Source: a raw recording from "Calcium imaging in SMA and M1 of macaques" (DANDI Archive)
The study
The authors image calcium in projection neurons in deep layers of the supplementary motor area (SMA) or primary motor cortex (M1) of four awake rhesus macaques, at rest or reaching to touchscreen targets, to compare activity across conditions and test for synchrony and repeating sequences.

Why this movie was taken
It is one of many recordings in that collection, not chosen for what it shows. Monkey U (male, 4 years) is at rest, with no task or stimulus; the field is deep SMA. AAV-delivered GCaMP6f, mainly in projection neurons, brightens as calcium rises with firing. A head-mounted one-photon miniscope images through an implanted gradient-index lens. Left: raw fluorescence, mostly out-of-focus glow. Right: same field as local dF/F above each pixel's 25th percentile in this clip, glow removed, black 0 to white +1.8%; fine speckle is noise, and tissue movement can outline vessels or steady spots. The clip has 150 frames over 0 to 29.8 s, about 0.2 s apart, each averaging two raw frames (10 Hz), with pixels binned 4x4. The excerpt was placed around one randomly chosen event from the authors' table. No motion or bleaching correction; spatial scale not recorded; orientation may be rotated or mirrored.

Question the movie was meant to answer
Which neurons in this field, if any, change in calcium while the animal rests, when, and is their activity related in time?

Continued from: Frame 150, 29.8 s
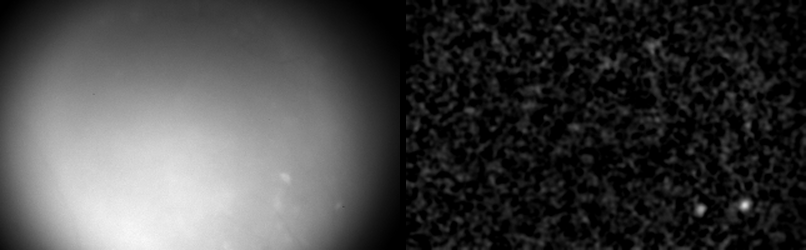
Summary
Deep SMA projection neurons, probably mostly layer 5 pyramidal cells, turn synaptic input into spikes. Calcium entering with those spikes brightens GCaMP6f, which then fades. In this field most sources faded with time constants of about 2 to 4 s, slower than the hundreds of milliseconds expected after a few spikes. At rest, a few cells left baseline in separate episodes while most of the field stayed at noise level.

An adjacent pair began on a plateau, left it near 3 s and wound down over several seconds. A soft source near the lens margin was raised from about 1.6 to 5 s. One upper-edge neuron burst at 5.4, 10.8, 15.6, 18.4 and 26.2 s. The lower-field neuron peaked at 14.0 s. It had two distinct neighbours: one flared at 8.6 and 15.4 s, the other peaked near 18.5 s. The neuron near the raw spots surged at 16.8 and 26.4 s, and an upper-field neuron, separate from the broad patch of the first seconds, peaked at 18.2 s. At 25 to 26 s a lower-edge cell, a source beside the dark speck, the neuron near the raw spots and the upper-edge neuron started within about a second.

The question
The movie answers this partly. It shows clearly that some neurons change while the animal rests. The best supported are the initial pair, the upper-edge neuron, the lower-field neuron and its second neighbour, the neuron near the raw spots, the upper-field neuron and the lower-edge cell.

Their relation in time is not resolved. Several were raised together near 18.4 s, but their onsets were spread over about two seconds and slow decay extends the overlap. Both bursts of the neuron near the raw spots began within about 0.6 s of an upper-edge burst, in opposite orders. Two pairings are a hint, not a demonstration. I saw no field-wide synchrony of cell bodies. The out-of-focus glow did drift by a few per cent, almost equally everywhere, but the processing removes it and its source is unknown. Thirty seconds with few events cannot exclude weak coupling or sequences. Streaks that travel along curved paths are probably vessels; sideways tissue motion was very small.

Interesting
1. Signals fade slowly. The neuron near the raw spots declined with nearly the same time constant after both bursts (about 3.0 and 2.8 s), and similarly slow decays occur in other recordings of this collection. Slow clearance or buffering by the indicator therefore explains long tails at least as well as persistent firing. Persistent low-rate firing is better supported in the upper-field neuron, which dipped and recovered during 20 to 21.4 s. Simultaneous electrophysiology would test both.

2. Three arms left the neuron near the raw spots in the same directions at both bursts and faded in under a second while its soma stayed bright. The lower-field neuron showed a forked process at 13.6 to 14.4 s, and the lower-edge cell one at 25 to 26 s. I am moderately confident that these are dendrites carrying burst-evoked calcium; in mouse layer 5 neurons dendritic signals also decay faster than somatic ones (PMC6974354). Two-photon imaging or sparse labelling would test this.

3. The most distinct raw spot stayed bright without a clear calcium episode of its own. It could be a quiet neuron, or an unhealthy cell that overexpresses indicator or has it in its nucleus. I am unsure which. Longer recordings during reaching, then histology, would help separate these.

